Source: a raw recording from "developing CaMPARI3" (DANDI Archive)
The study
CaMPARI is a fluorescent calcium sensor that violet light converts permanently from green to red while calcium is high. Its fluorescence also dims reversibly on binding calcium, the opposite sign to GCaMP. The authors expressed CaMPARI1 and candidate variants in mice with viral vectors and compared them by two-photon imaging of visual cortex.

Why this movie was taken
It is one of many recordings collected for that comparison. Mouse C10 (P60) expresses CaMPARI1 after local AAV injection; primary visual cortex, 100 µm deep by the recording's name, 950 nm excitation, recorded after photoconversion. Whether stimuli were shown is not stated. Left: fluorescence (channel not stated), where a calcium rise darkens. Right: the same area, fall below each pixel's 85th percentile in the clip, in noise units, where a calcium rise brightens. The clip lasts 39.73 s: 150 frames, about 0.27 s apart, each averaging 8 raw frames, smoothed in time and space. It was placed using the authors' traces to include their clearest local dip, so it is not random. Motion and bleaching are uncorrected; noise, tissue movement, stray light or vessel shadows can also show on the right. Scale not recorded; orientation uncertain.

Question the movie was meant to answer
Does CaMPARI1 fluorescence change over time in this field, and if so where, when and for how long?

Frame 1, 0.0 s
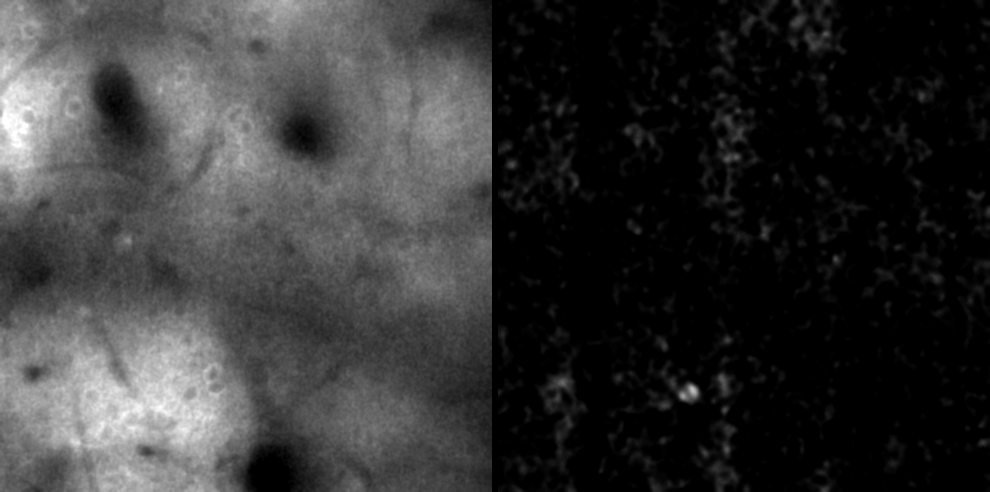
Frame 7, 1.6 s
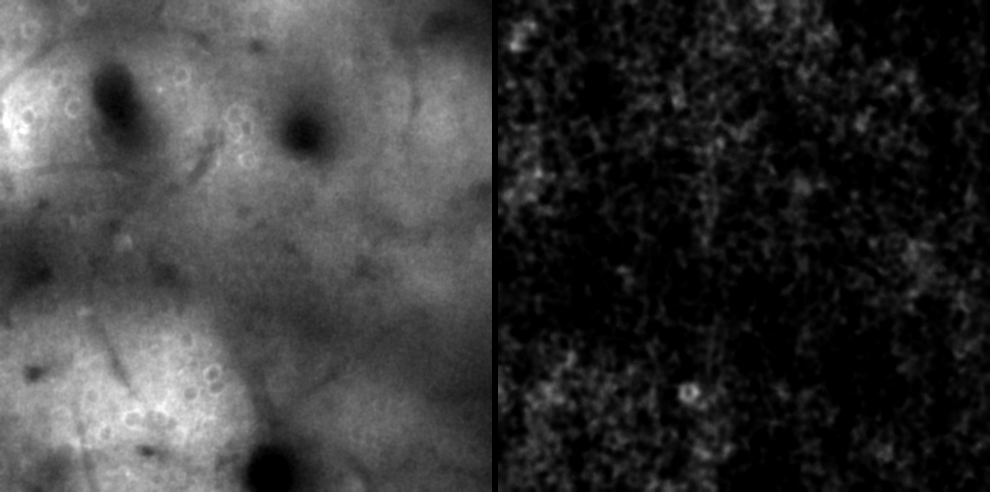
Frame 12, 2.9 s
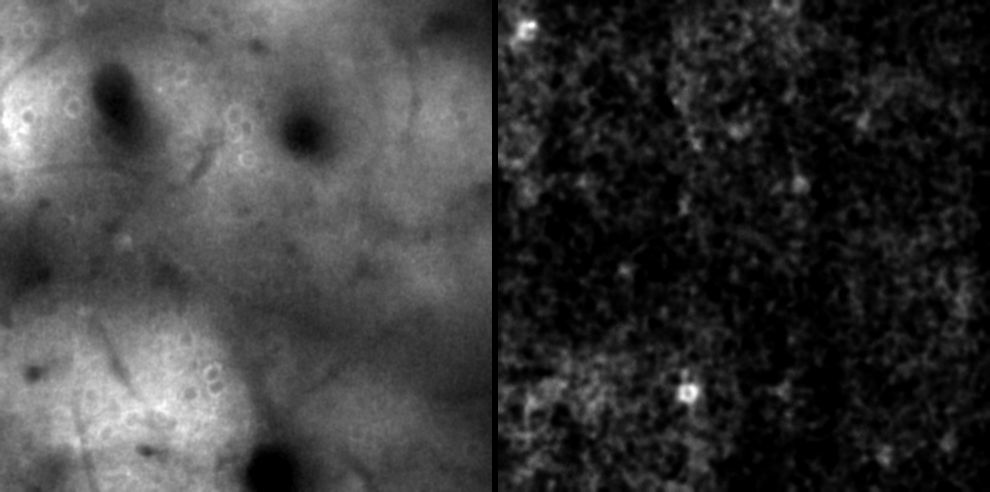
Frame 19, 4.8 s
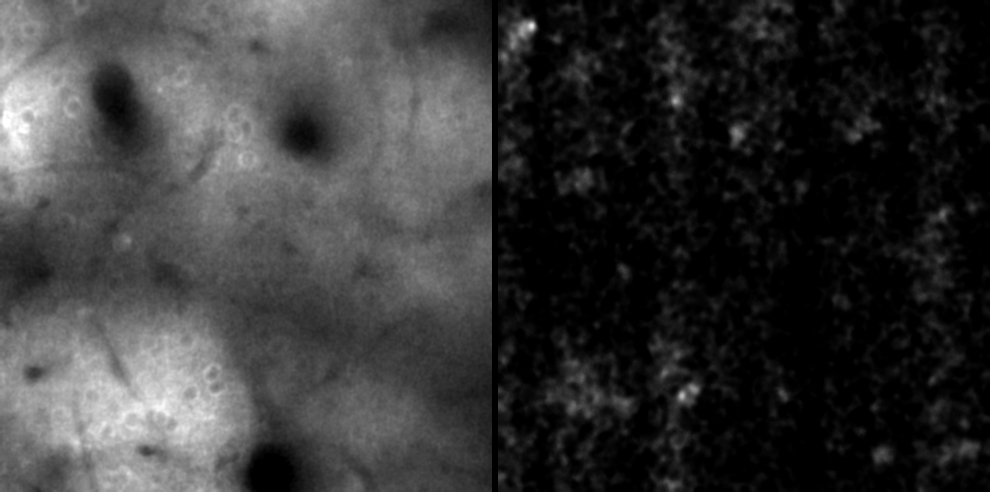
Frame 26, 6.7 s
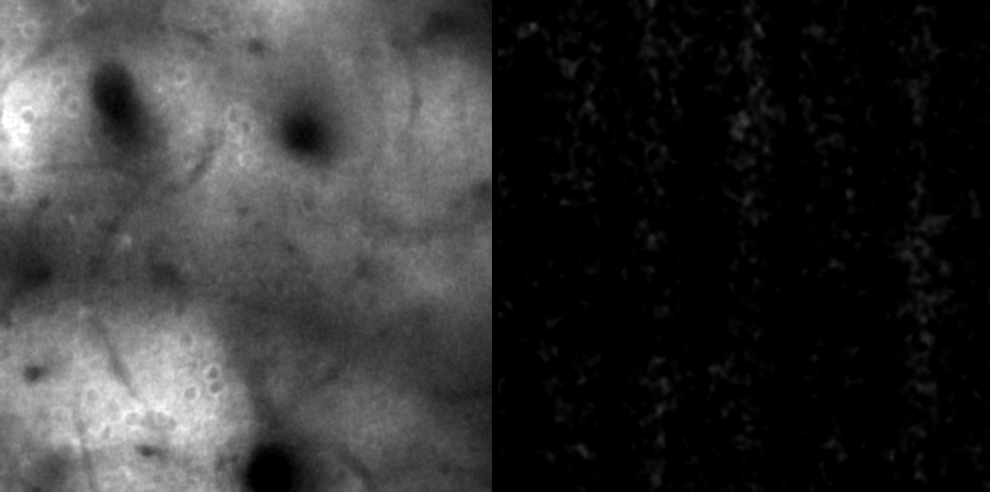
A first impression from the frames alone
Field-wide dimming of a few percent returning about every 12 s. Seen: broad falls begin near 0.5, 12, 24 and 35.7 s and are roughly proportional to local brightness, with cell rings still sharp. Known: gratings drive V1 neuropil, and they also lower the signal of inert GFP through blood absorption. Inference: a repeated visual stimulus is likely, but both calcium and blood dim this sensor, so the two would add together instead of opposing as they would for GCaMP. Neuropil responses measured with this family of sensors could therefore be overestimated.

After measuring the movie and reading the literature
Visual cortex dims with every likely grating presentation
The imaged patch of mouse visual cortex dims by about 2-3% in a 12-s rhythm locked to the start of recording in six of six recordings from four mice, matching this sensor family's published 4-s moving-grating, 8-s blank protocol; a calcium response is the likeliest cause but was not isolated from blood effects.

No stimulus log, blank-screen run or calcium-insensitive fluorophore exists among these files, so the cause below is inferred; what is seen is a rhythm.

The first reader saw the whole field dim by a few percent about every 12 s. That holds: four of four expected falls occur in the main movie, and 99% of small blocks darken. Lateral movement is at most 0.06 px and fine detail fades with the mean, so drift and blur do not explain it. The vertical bands are a separate pattern.

The decisive test was the clock. Clips cut from different points of six recordings, four mice, share a 12.00-s period and phase (p = 0.0002; one recording per mouse, p = 0.0003-0.013). After phase 8 s, 20 of 20 scorable cycles fall, 19 by more than 0.8%; phases away from it mostly rise. Smoothing and excerpting cannot create that shared phase, although choosing clips with a clear local dip may favour large responses. It is not the only change: 23 steep falls lie outside the window against 21 inside, and the map in main repeats weakly (r 0.23).

Earlier CaMPARI work used 4 s of grating and 8 s of blank at 950 nm and 30 Hz; the CaMPARI1 study used 4 s gratings with 4 or 8 s gray. D5 is labelled as visually stimulated. A repeated stimulus is therefore strongly supported.

Why it dims is less certain. In 9 of 15 scored cycles, including all three in main, half the fall comes within 0.6 s of the inferred onset. After simulated smoothing, an immediate response gives 0.35-0.57 s and a 1-s delayed one 1.4-1.7 s. That favours calcium in neuropil, a known V1 response. But 6 of 15 cycles are slower, including all three at 160 um in the same mouse. Laser power is unlikely because in one C8 movie 23% of blocks do not dim, in a repeating map.

Blood may contribute. Gratings lower inert GFP in V1, and two lumens in main reach minimum later than their surrounds. But this is two trials, one of two vessels failed a patch control, and the dark-versus-bright comparison held in four of five movies and reversed in one. The idea that blood and calcium add, inflating the response, is reasonable but untested.

The nearest paper opened, PMC9871923, shows the per-cell version of this response. What is left is its field-wide form and the recovered stimulus timing. The CaMPARI3 paper was not found.

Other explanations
1. Blood absorption as main cause (about 15%) or minor same-sign part (about 45%). For: gratings lower inert GFP in V1 two-photon imaging; recovery takes about 3 s after phase 12; 6 of 15 cycles fall slowly. In main, 2 of 2 measurable lumens reach minimum at 4.1 s, their surrounds at 1.5 and 2.2 s (two trials). Against: fast falls in 9 of 15 cycles; in a patch control 1 of 2 vessels was unremarkable (70th percentile) and 1 at the 3rd; only 1 of 3 main vessel areas enlarged with a lag. Addition of calcium and blood is untested.
2. Laser power or detector gain (about 4%). For: roughly proportional fall in both C10 movies; main's map repeats weakly. Against: in one C8 movie (other3) 23% of blocks do not dim and its map repeats, r 0.71; dip size varies with trial. Only a log would exclude it for main.
3. Monitor stray light (under 2%): would be equal at all pixels; the fall scales with F in the C10 movies (r2 0.53, 0.79), weakly elsewhere (0.14-0.22).
4. Photoconversion light, also a 12-s cycle in this lab (under 2%): irreversible, so should leave lasting steps; C5, not described as post-conversion, also cycles.
5. Movement (under 3%): at most 0.1 px lateral; small axial shift not excluded.
6. Spontaneous rhythm (under 1% for the locked part): would not lock to recording start in four mice. It may explain the 23 falls outside the window.

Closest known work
Nearest: PMC9871923 (opened, passages): CaMPARI1 in mouse V1, 950 nm, 30 Hz, 4-s gratings then gray, neurons dim; same sensor and experiment, per-cell analysis. Left as new: only the field-wide dip in these raw files and the recovered 12-s clock.
PMC6202339 (opened, passages): CaMPARI2, 4 s grating + 8 s blank, neuropil correction r = 0.6; different variant.
PMC10570384 (opened, passages): 4 s + 8 s gratings for CaMPARI2 photoconversion; different readout.
PMC5519560 (opened, passages): grating-evoked V1 neuropil responses, coherent to at least 200 um, larger under light anaesthesia; same biology with OGB/GCaMP6s.
PMC12119086 (opened, passages): gratings reduce inert GFP signal in V1 by blood occlusion; already advises GFP controls; 'CaMPARI' not among the passages returned.
PMC8270975 (opened, passages): variable vascular onsets, slowed by anaesthesia; somatosensory cortex.

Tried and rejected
Vessel area as a blood clock: inconsistent between vessels. Late-minus-early dimming, darkest 2% against bright half: 4 of 5 V1 movies show the dark patches 0.3-0.8% more late-weighted; C10 160 um is reversed (-1.21 against -1.75), so no reliable vascular sign. Movement, blur, saturation and column bands as cause of the field mean: not supported.
Excerpting and averaging: clips were chosen to include a clear local dip, which could favour active cycles and large dips, but was not chosen by 12-s phase and cannot set a common phase across recordings. I did not redo it on unselected stretches. Smoothing (0.4 s) and 8- or 12-frame averaging cannot create a 12-s period but advance apparent onset (simulated). The 85th-percentile right panel was not used. All measures came from 8-bit left panels converted with the stated contrast.

